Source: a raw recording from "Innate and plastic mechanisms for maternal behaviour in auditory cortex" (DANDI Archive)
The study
The authors image calcium in excitatory or inhibitory neurons of the auditory cortex of female mice while playing pure tones, recorded pup distress calls, or calls morphed in tempo. They ask how much of the cortex's sensitivity to pup calls is innate, and how experience with pups and oxytocin shape it. 'Prototypical' calls have the most common interval between syllables.

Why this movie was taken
It is one of many recordings collected to compare cell types, sounds and levels of pup experience; it was not chosen for what it shows. Mouse EV44 (C57BL/6) is a virgin female that had been co-housed with a mother and litter. Her left auditory cortex is imaged in vivo by two-photon microscopy, with a calcium indicator (name not recorded) in inhibitory neurons; a cell brightens as calcium rises with firing. Prototypical calls (file labels 71b, j6a, 61f) were played, but sound times are not stored. One grey panel, 230 frames about 0.26 s apart, 0 to 58.62 s, cut from raw frames 281-514 of 1220. Each frame is a running mean over about 1.3 s with slight smoothing, so fast events are blurred; fine flicker is photon noise. Motion and bleaching are uncorrected, contrast is fixed, and scale and orientation are unknown.

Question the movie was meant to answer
Do inhibitory neurons in this field change in brightness during the recording, and if so which cells, when, for how long, and together or separately?

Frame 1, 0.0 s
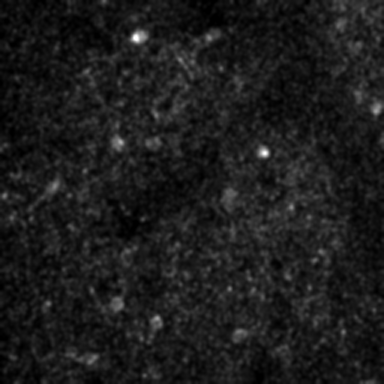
The labelled cells are GABAergic interneurons of auditory cortex, the local brake on the excitatory network. Only about a dozen cell bodies stand out, scattered singly or in pairs, as expected where inhibitory cells are a minority, roughly a fifth of neurons in mouse cortex (PMC10107844). Between them lies a mesh of dendrites and axons, and an elongated cell at the far left extends a tapering process. The dark patches are probably blood vessels, their shadows or unlabelled cell bodies.

In other work, sound reaches such interneurons through thalamic and local excitatory synapses; spikes open voltage-gated calcium channels, and the indicator brightens, then fades over a second or so as calcium is cleared. Their GABA release sharpens the timing and selectivity of excitatory cells, and in females this inhibition is remodelled by pup experience and oxytocin. The recording asks how these cells respond to typical pup calls in a co-housed virgin.

At the start, two compact cells far apart are clearly the brightest, while most others are dim but visible. Those two may be firing, but high indicator expression or a filled nucleus would look the same in one frame. The glow of the mesh could likewise be resting label or raised calcium, so one frame cannot show whether the field is quiet; only changes over time can separate activity from resting brightness.

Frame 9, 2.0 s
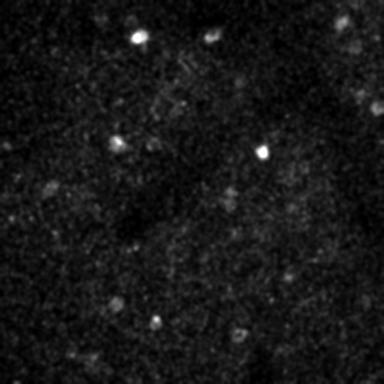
Several interneurons brighten together here, and the mesh of dendrites and axons around them brightens first, which suggests a shared calcium response already under way. The mesh is highest near 0.4 s and loses about a fifth of its brightness by 2.0 s. The upper bright cell, the left-of-centre cell beside its dimmer neighbour, the edge cell and a small lower soma reach high levels by about 1 s, while the far upper corner cell climbs to 2.0 s. The compact central cell stays steady until about 1 s, then nearly doubles. The edge cell loses half its peak by 2.0 s.

Staggered somatic peaks do not exclude common drive: in striatal interneurons, synchronous neuropil activity also precedes the somatic signal (PMC6338468). Indicator kinetics, sustained firing and running averaging could spread the peaks further.

Some depth change is also likely. The far-left cell loses its tapering process, far too fast for real retraction, and one lower soma comes to show a ring, cytoplasm around an indicator-free nucleus. The field does not slip sideways, so the shift is probably small. No sound can be assigned to the response.

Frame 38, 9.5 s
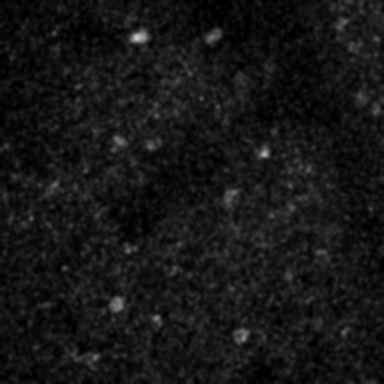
Many of the interneurons that had brightened now fade together, as expected if calcium is cleared after a shared burst, while the central cell alone holds its signal. The upper bright cell loses more than half its brightness by 3.6 s, the left-of-centre cell falls by almost half by 3.1 s and is dim by 4.6 s, and the edge and far upper corner cells dim over the same period. The mesh has already settled to its resting level by about 3 s.

The central cell stays near its peak until about 5 s, then declines gradually, to about two-thirds at 6.9 s and under half at 8.2 s. Three seconds at plateau outlasts the decay of one brief burst, so it probably kept firing or fired repeatedly. Its fading makes a fixed, indicator-filled nucleus an inadequate explanation for its glow.

The upper bright cell reaches its minimum near 7 s and partly recovers by 9.5 s. The ring-shaped soma and the cell below the central one stay nearly steady, arguing against a large focus change, though small local shifts remain possible. None of this can be tied to a call from these frames alone.

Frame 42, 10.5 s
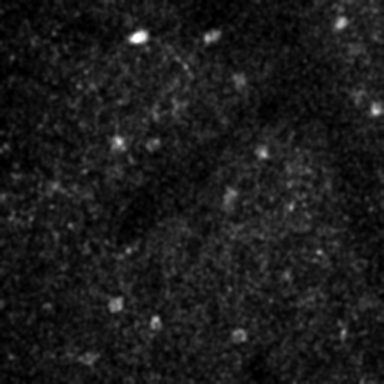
A field-wide calcium response recurs: the mesh of dendrites and axons and many interneurons brighten together, about ten seconds after the mesh first peaked. Nine-tenths of the field gains brightness and almost none loses it, with less than a pixel of sideways movement, which fits rising calcium in many processes better than a new imaging plane. The upper bright cell, the left-of-centre cell and its neighbour, the far upper corner cell, the edge cell and a small lower soma all climb, the corner and edge cells two- to four-fold. Running averaging can stretch an abrupt onset into such a ramp.

The response is selective: the central cell does not join, and the ring-shaped soma and the cell below the central one change little.

No sound time is stored, but two other pup-call recordings from this mouse show mesh rises every 10.24 s, at the same point of a 40-frame cycle as this rise. That clock-like spacing points to a trial schedule, most simply sound presentation, recruiting the cells through thalamic and local excitation. A sound-triggered body twitch or arousal could contribute; in mice, tones readily evoke such twitches (PMC13326863).

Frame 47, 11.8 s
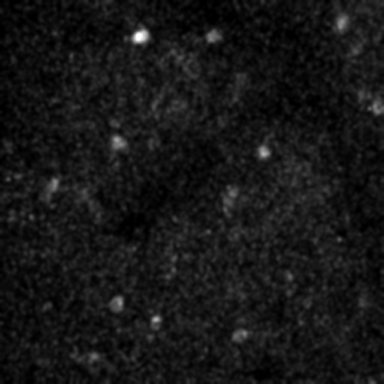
The shared response subsides: the mesh of dendrites and axons falls back to near its resting level by 11.8 s, and the interneurons follow at different speeds. The edge cell holds its brightness until about 11.0 s, then loses half of it by 11.8 s, as expected if firing stopped and calcium was being cleared. The far upper corner cell peaks near 10.8 s and then dims, the upper bright cell peaks near 11 s and is still strong, and the cell left of centre falls only modestly. The central cell is as bright or slightly brighter, so this is not a uniform loss of signal.

The somata thus outlast the mesh by about a second, which slower somatic indicator decay or continued firing could explain.

Tissue movement probably adds to the change at the very end. The left cell's dim neighbour fades, the elongated far-left soma strengthens and several somata change outline, as expected when the imaging plane cuts different parts of them. The field has begun to slip sideways by 11.8 s, after most of the fading was under way, so movement does not explain away the joint rise.

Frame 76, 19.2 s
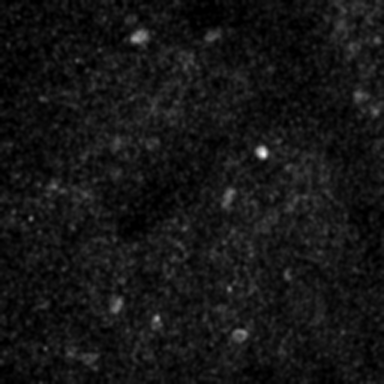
A brief movement of the tissue, rather than a shared calcium response, best explains the first part of this interval. Between about 12.0 and 13.6 s the field slips sideways by roughly a quarter of a soma width and returns. At 13.1 s the upper bright cell and the central cell dim together, while the elongated cell just below the central one brightens and shows a tapering process. Below the left-of-centre cell another soma appears with a long thin neurite nearby, and a second corner cell emerges. By 14.3 s most of this has reversed. Some parts of the field gain and others lose, as when a different plane is cut.

The central cell then brightens to 15.4 s and stays fairly bright to 19.2 s, while the cell left of centre sinks unevenly toward background and the far upper corner cell fades.

The upper cell's drop after 17.9 s is a better candidate for calcium clearance, since the central cell and lower ring-shaped soma stay clear, though local movement remains possible.

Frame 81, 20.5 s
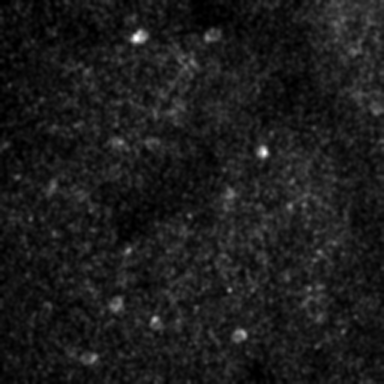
The whole mesh of dendrites and axons brightens again, about ten seconds after its previous rise, so a third shared calcium response is probably beginning. The mesh climbs from about 19.7 s and is over a quarter brighter by 20.5 s, in nearly every part of the field and most clearly in the far upper corner and lower right. The field hardly slips sideways, unlike at 13.1 s, and there is no balancing set of dimmer areas, so a plane that simply happens to be richer in processes is a weaker explanation.

The somata join unevenly. The upper bright cell recovers mainly after 20.0 s, the left-of-centre pair re-emerges faintly, and the small lower soma and lowest-left soma strengthen. The elongated cell below the central one keeps about the same signal but is veiled by the brighter mesh. The central cell stays bright, dimming slightly at the end.

Regular recurrence fits a repeated stimulus recruiting synapses and axons across the area. Some local depth change may accompany it, as the second upper cell and a lower-left soma come to look more ring-like.

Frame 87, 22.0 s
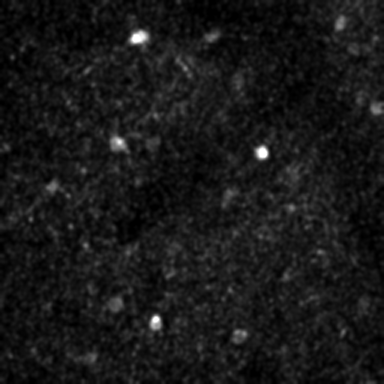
The same set of interneurons that rose together near 10 s brightens again, following a peak of the surrounding mesh, so a shared calcium response best explains it. The mesh of dendrites and axons peaks at 21.0 s and drops back within a second, while the somata are still climbing. The left-of-centre cell more than doubles and shows a process from about 21.2 s. The small lower soma, the edge cell and the upper bright cell strengthen too, and the far upper corner cell emerges by 21.5 s. The central cell dips near 21.0 s, then climbs steeply to more than double; it did the same kind of late rise after the first mesh peak, but not near 10 s.

The mesh may lead because it sums synaptic and axonal calcium from many cells, while each soma responds later or fires for longer.

Some exchange remains: the lowest-left soma weakens, its ring-like neighbour above looks filled and dimmer, and a faint soma appears below the second upper cell. A small evoked movement in depth could cause this and the central cell's brief dip. The third rise at ten-second spacing makes chance movement unlikely as the main cause.

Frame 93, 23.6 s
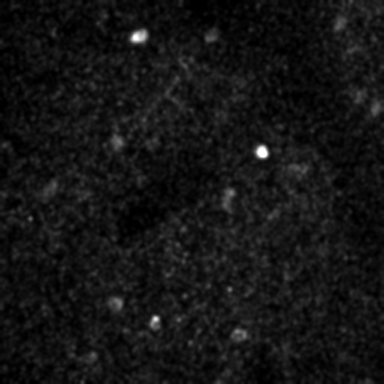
The interneurons that brightened together by 22.0 s now fade together, most simply because calcium is cleared after a shared burst. By 23.6 s the left-of-centre cell has lost more than half its brightness along with its short process, the small lower soma and edge cell almost half, and the far upper corner cell about a third. The mesh of dendrites and axons is already at its resting level, and the field does not slip sideways. The upper bright cell dims by about a fifth, and the central cell, which rose last, peaks near 23 s and stays bright.

Some structures change in a way that calcium alone does not explain. The elongated cell below the central one regains a clearer outline from about 22.8 s, partly because the mesh around it has dimmed. A thin, forked neurite, probably a dendrite, emerges between the upper pair and the left cell as the short segment beside it fades, which suggests a small change of plane.

A one-to-two-second decline shared by several cells suits the indicator's expected clearance, though kinetics alone cannot prove it.

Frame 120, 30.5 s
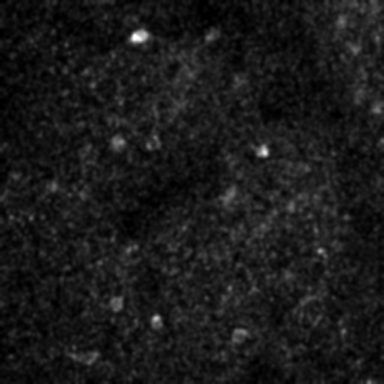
The tissue moves between about 25.5 and 27.5 s, but the central interneuron's longer decline may also include a real fall in calcium. It falls to a third of its starting brightness by 27.1 s and only partly recovers by 30.5 s. The upper bright cell and the small lower soma also dip, reaching their lowest near 27 s, yet both rebound by 28.2 s. If the plane had simply returned, the central cell should have rebounded too, so reduced firing is plausible, though a small local displacement could also keep it dim.

The movement is well supported, because the field slips sideways by one to two pixels and back. As those somata dim, the lower-left soma sharpens into a bright ring around its nucleus, and the lowest-left cell reveals a lateral process that persists. Between the upper pair and the left cell, successive neurite segments replace one another, too quickly for growth.

From about 30 s the mesh of dendrites and axons starts to brighten again, just as a ten-second cycle predicts, and the upper bright cell begins to climb with it. A further shared calcium response is probably starting.

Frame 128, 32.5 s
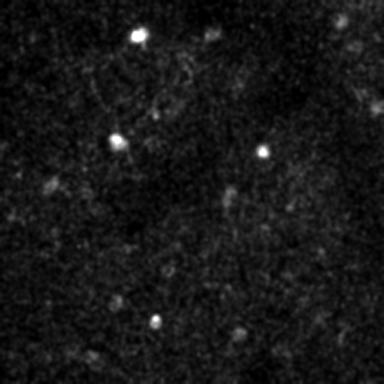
The same group of interneurons brightens again around a fourth clear peak of the mesh, so a recurring shared calcium response is now the best reading. The mesh of dendrites and axons peaks at 31.2 s, brighter across nearly the whole field with almost no sideways slip, and fades by 32.5 s. The left-of-centre cell climbs from about 31.2 s to roughly three times its starting brightness, joined by the upper bright cell, the small lower soma, the edge cell and the far upper corner cell. The central cell again dips slightly near 31.5 s, then doubles within a second.

Some depth change accompanies it: the left cell's ring-like neighbour fades, paired neurite strands below the upper pair come and go, and the lowest-left cell loses its lateral process. An evoked twitch of the animal could produce this with each response.

The mesh has peaked near 0.4, 10.5, 21.0 and 31.2 s. Vessel-diameter oscillations near 0.1 Hz would not be expected to keep such exact time, nor to hold the same position in a 40-frame cycle in other recordings. Scheduled sounds, probably the calls, are the simplest cause, though their times are not stored.

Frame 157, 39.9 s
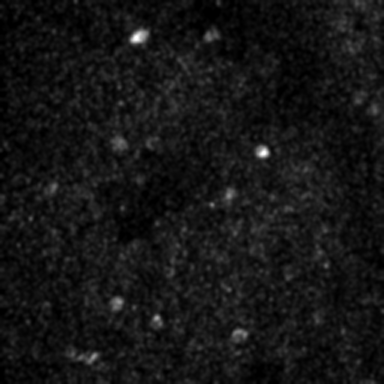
The left-of-centre interneuron stays very bright for about three seconds, far longer than after earlier mesh peaks, so it probably fires repeatedly before its calcium falls. It holds until about 35.1 s, drops to half by 36.3 s, then fades slowly to 39.9 s.

The start of that drop overlaps a movement of the tissue, so it is not a clean calcium decay. Between about 34.3 and 35.8 s the field slips sideways by about 1.5 pixels and back; the cell's neighbour flares as a filled soma and fades, while the central cell and the small lower soma dip and then recover. The left cell does not recover when they do, which favours a real fall in its calcium. The upper bright cell stays high through 36.3 s and declines gently.

After 37.4 s the small lower soma dims sharply, the far upper corner cell dissolves into haze, and the lower-left soma and the lowest-left cell with its lateral process strengthen, much as at 27.1 s. Depth change probably contributes there, although the field hardly slips. The mesh stays near its resting level, so no shared response occurs in this late part.

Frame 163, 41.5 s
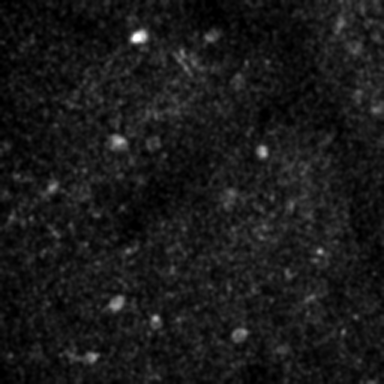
The mesh of dendrites and axons brightens again on its ten-second schedule, but this shared response is weaker than the earlier ones. From about 40.4 s the mesh rises by roughly a seventh to a maximum near 41.2-41.5 s, across most of the field and without a sideways slip. The left-of-centre cell doubles between 39.9 and 41.5 s and its neighbour's ring becomes clearer. The upper bright cell dips to 40.4 s and then recovers, the lower-left soma strengthens, and the edge and small lower cells gain little.

The central cell dims and narrows as the mesh peaks, as it also did near 21.0 and 31.5 s. Either inhibition from other interneurons or a small evoked movement in depth could cause that dip.

The paired neurite strands below the upper pair, last seen around 32 s, reappear from 41.0 s, with the faint soma below the second upper cell noted at 22 s. They return with each mesh peak, so calcium in those branches, a repeated small shift, or both could reveal them. A smaller response to a repeated sound is common: auditory cortex recruits different ensembles from trial to trial (PMC12685297).

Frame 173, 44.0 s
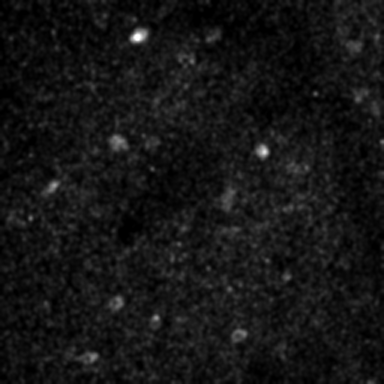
The shared response fades and the left-of-centre interneuron completes its rise and fall, as expected for a burst of firing followed by calcium clearance. The mesh of dendrites and axons is back near its resting level by about 43 s. The left cell peaks at 42.2-42.7 s, roughly a second after the mesh, and loses over 40% of its peak by 44.0 s. The upper bright cell, partly hidden by clipped brightness, peaks near 43 s and then loses a quarter. The central cell recovers from its dip to about 43.3 s and dims only slightly afterwards, again later than the others.

Small changes of plane probably add detail. The left cell's neighbour is faintest near the left cell's peak and returns afterwards. The paired strands below the upper pair break up after 42.2 s, and a thin process, probably a dendrite, runs from there toward the left cell at 42.7 s, then fades. The left cell's short process persists to about 43.5 s while its soma dims.

The field does not slip sideways, so large movement is unlikely; the sequence of mesh, left cell and central cell resembles the earlier cycles at lower strength.

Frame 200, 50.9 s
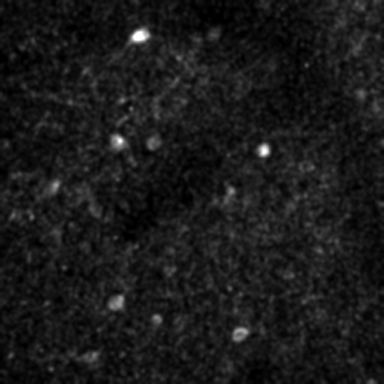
The interneurons fade to a deep trough and then brighten with a new rise of the mesh, which again arrives on the ten-second schedule. The left-of-centre cell sinks almost to background by 47.6 s. The upper bright cell holds to 46.3 s, then halves, while the central cell dims gradually and stays low to about 49 s. The lowest-left cell shows its lateral process most clearly at 47.6-48.6 s, as in an earlier trough, so depth probably contributes, although the field does not slip sideways.

The recovery comes in two steps. The upper cell, and less clearly the left cell, begin to climb from 48.6 s, before the mesh changes, which could be a returning plane or individual firing. The mesh then brightens after 50.2 s, and by 50.9 s the upper, central and left cells are all strong, the ring-shaped soma brightens, the left cell's neighbour fills in, and processes emerge from the upper and left cells. Somata and neurites gaining together suits shared synaptic drive, as in the previous cycles, while the shrinking elongated cell shows that depth still changes somewhat.

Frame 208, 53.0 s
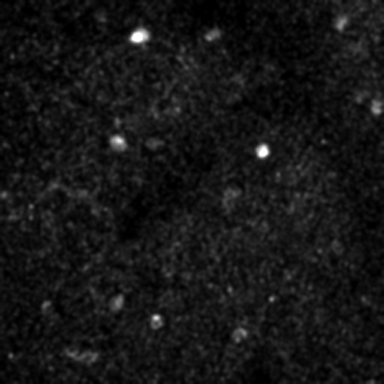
The shared calcium response peaks and then passes through the interneurons in much the same order as in earlier cycles. The mesh of dendrites and axons peaks near 51.5 s, brighter in nearly the whole field with less than a pixel of slip, and is back near rest by 52.7 s. The ring-shaped soma and lower-left soma peak with the mesh and then fall, which explains the ring-shaped cell's dimming. The central cell dips at 51.7-52.0 s, then recovers steeply by 52.7 s, while the upper bright cell and left-of-centre cell stay bright.

The edge cell, the far upper corner cell, the second upper cell and the small lower soma climb only after the mesh peak, strongest near 52.7-53.0 s. A fixed order of recruitment, with different delays in different cells, fits a repeated stimulus; a small twitch of the tissue evoked by it could add to the late gains and to the central dip.

Depth does change locally: the left cell's neighbour looks ring-like near 52.0 s, then almost vanishes, the paired neurite strands come and go, and the far-left soma disappears.

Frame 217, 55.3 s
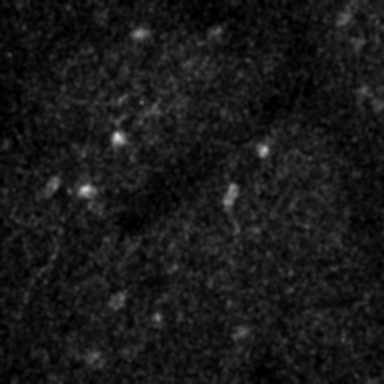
The tissue probably moves to a different depth, now with a sideways slip as well, because most interneurons shift the same way as their brightness changes. By 55.3 s the slip is about a quarter of a soma width. The upper bright cell fades from about 54.0 s and is dim by 55.3 s, while the central cell stays bright to 54.5 s and then drops. The elongated cell sharpens from about 54.3 s and shows its tapering process. Much the same exchange occurred at 13.1 s, which favours a changed plane over a shared fall in firing.

The left-of-centre cell weakens slightly, then brightens after 54.5 s as a process appears above it and its neighbour vanishes. Below it, a soma that was only haze at 54.8 s is bright by 55.3 s, with a long thin neurite, probably an axon or dendrite, nearby. The same soma and neurite appeared together at 13.1 s, so they have most likely re-entered the plane.

The mesh also brightens from about 54.8 s, off the ten-second schedule. Arousal or a body movement could raise calcium and shift the tissue at once, so firing may add to these gains but cannot be separated from movement here.

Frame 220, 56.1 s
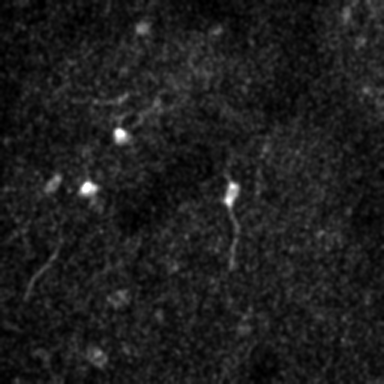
The tissue moves further, and a field-wide rise in calcium probably accompanies it, so some interneurons leave the plane while others brighten strongly. The slip reaches about half a soma width. The central cell fades until, by 56.1 s, only a weak haze and a faint beaded strand remain at its position, and the small lower soma dims, while the lower-left and lowest-left somata look more ring-like, as expected if cut nearer their nuclei.

The elongated cell now lies along the plane. Its tapering process lengthens downward, clearest after 55.8 s, and a shorter one emerges from its opposite end, showing a bipolar shape; growth could not be this fast. The left-of-centre cell and the soma below it brighten too.

Depth explains the lost cells, but probably not everything. The mesh of dendrites and axons brightens across the field, which the similar but smaller movement at 13.1 s did not do as strongly, and the elongated soma already exceeds its brightness then. Calcium raised by arousal or movement of the animal would fit, since this rise falls off the ten-second schedule; a fuller cut through these cells is the alternative.

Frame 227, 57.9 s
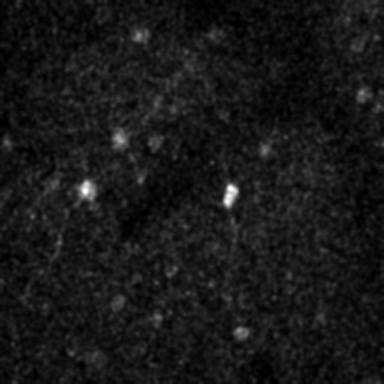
The tissue probably moves partway back toward a more familiar depth, while the elongated interneuron may also be holding raised calcium. The elongated cell brightens to about 56.8 s and its process reaches further down until about 57.3-57.6 s; by 57.9 s the process has mostly faded, yet the soma is still very bright. Because other cells are already exchanging around it, firing is more plausible here than before, though a thick soma can stay in plane longer than its thin process.

The left-of-centre cell first shows a clearer oblique process, probably a dendrite, then drops sharply between 56.8 and 57.3 s as its neighbour returns. The small lower soma, the edge cell and, faintly, the central cell reappear as the far-left soma and lowest-left cell fade, which favours movement over a common fall in firing. The long neurite briefly extends toward the soma below the left cell, so it may belong to that interneuron.

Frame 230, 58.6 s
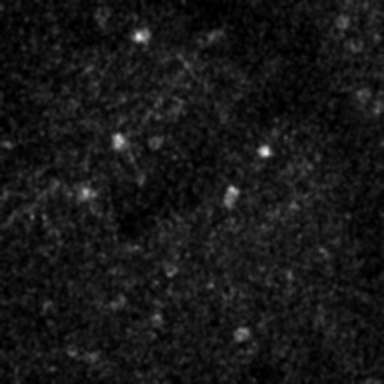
The tissue probably continues back toward its usual depth, returning familiar interneurons to the plane as those that entered after 54 s leave. The central cell climbs steeply from a weak haze to a compact, bright soma by 58.6 s, while the upper bright cell strengthens and the far upper corner cell re-emerges. Over the same 0.7 s the elongated cell dims steadily and its process is lost by about 58.4 s. The soma below the left-of-centre cell also fades, briefly showing short processes at 58.1 s before its long neurite disappears.

The mesh of dendrites and axons falls back over the same period. The reversal therefore fits both a returning plane and calcium clearing after a movement- or arousal-linked rise; the elongated cell keeps its outline while dimming, so some clearance is plausible there.

The left-of-centre cell gains only modestly and its neighbour stays visible. The recording ends with a shared response recurring about every ten seconds well supported, and most simply explained by scheduled sounds, but without stored sound times it cannot be proved to be a response to pup calls.

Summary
GABAergic interneurons restrain and time the excitatory network of auditory cortex; when they fire, calcium enters and their indicator brightens. Here the mesh of their dendrites and axons brightens across the field by 15-40% at about 0.4, 10.5, 21.0, 31.2, 41.2 and 51.5 s, weakest at 41.2 s. At most of these peaks nearly every part of the field gains, almost none dims, and the field slips sideways by about a pixel or less, so raised calcium explains them better than a moving plane. A subset of somata follows: the upper, left-of-centre, edge, far upper corner and small lower cells peak from about 0.3 to 2 s after the mesh, with some exceptions, then fade over one to several seconds. The central cell usually rises later, sometimes after a brief dip, and does not join near 10 s. The left-of-centre cell stays bright for about three seconds after the 31 s response, probably through repeated firing. Tissue movement is separate and clearest at 12-13.6, 25.5-27.5, 34.3-35.8 and 54-58 s, when the field slips sideways and cells trade places. Around 56 s the mesh brightens as well, off schedule, so movement or arousal of the animal may have raised calcium too.

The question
Yes. Interneurons change in brightness, many of them together about every 10.2 s and for one to several seconds, and some separately. The central cell's plateau from 2 to 5 s and the left-of-centre cell's long bright phase to 35 s are the best individual events, though the start of the latter's fall overlaps a movement. The spacing is the same, and falls at the same point of a 40-frame cycle, in two other recordings of this mouse and one of a pup-naive mouse played pitch-shifted calls, but is not clear in two recordings of a third mouse. It therefore most likely follows scheduled sound presentations. Because sound times are not stored, selectivity for prototypical calls cannot be judged, and a sound-evoked twitch or arousal may contribute; tones evoke such twitches in mice (PMC13326863). Local depth changes also accompany the responses, so the sizes of somatic changes are uncertain.

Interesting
First, the clock-like recurrence argues against slow vessel oscillation, which should not keep step with a 40-frame cycle across recordings. I am confident of the recurrence and fairly confident of a stimulus-locked cause. Sound times, a face or body camera, and a calcium-independent red marker would separate sound, twitch and depth.

Second, the mesh usually peaks before the somata, and the central cell dips at several of those peaks before rising. In striatal interneurons, synchronous neuropil activity also precedes somatic signals (PMC6338468). The dip could be inhibition from neighbouring interneurons or a small evoked movement; confidence in the cause is low. Faster imaging of a motion-corrected volume would test it.

Third, the elongated cell shows processes from opposite ends at 56.1 s and becomes much brighter than when a similar plane was cut at 13 s. A bipolar shape suggests a VIP cell, as such cells are bipolar in mouse auditory cortex (PMC4460767), and arousal could drive it. Subtype confidence is low, since orientation is unknown. A depth stack and VIP labelling would decide.

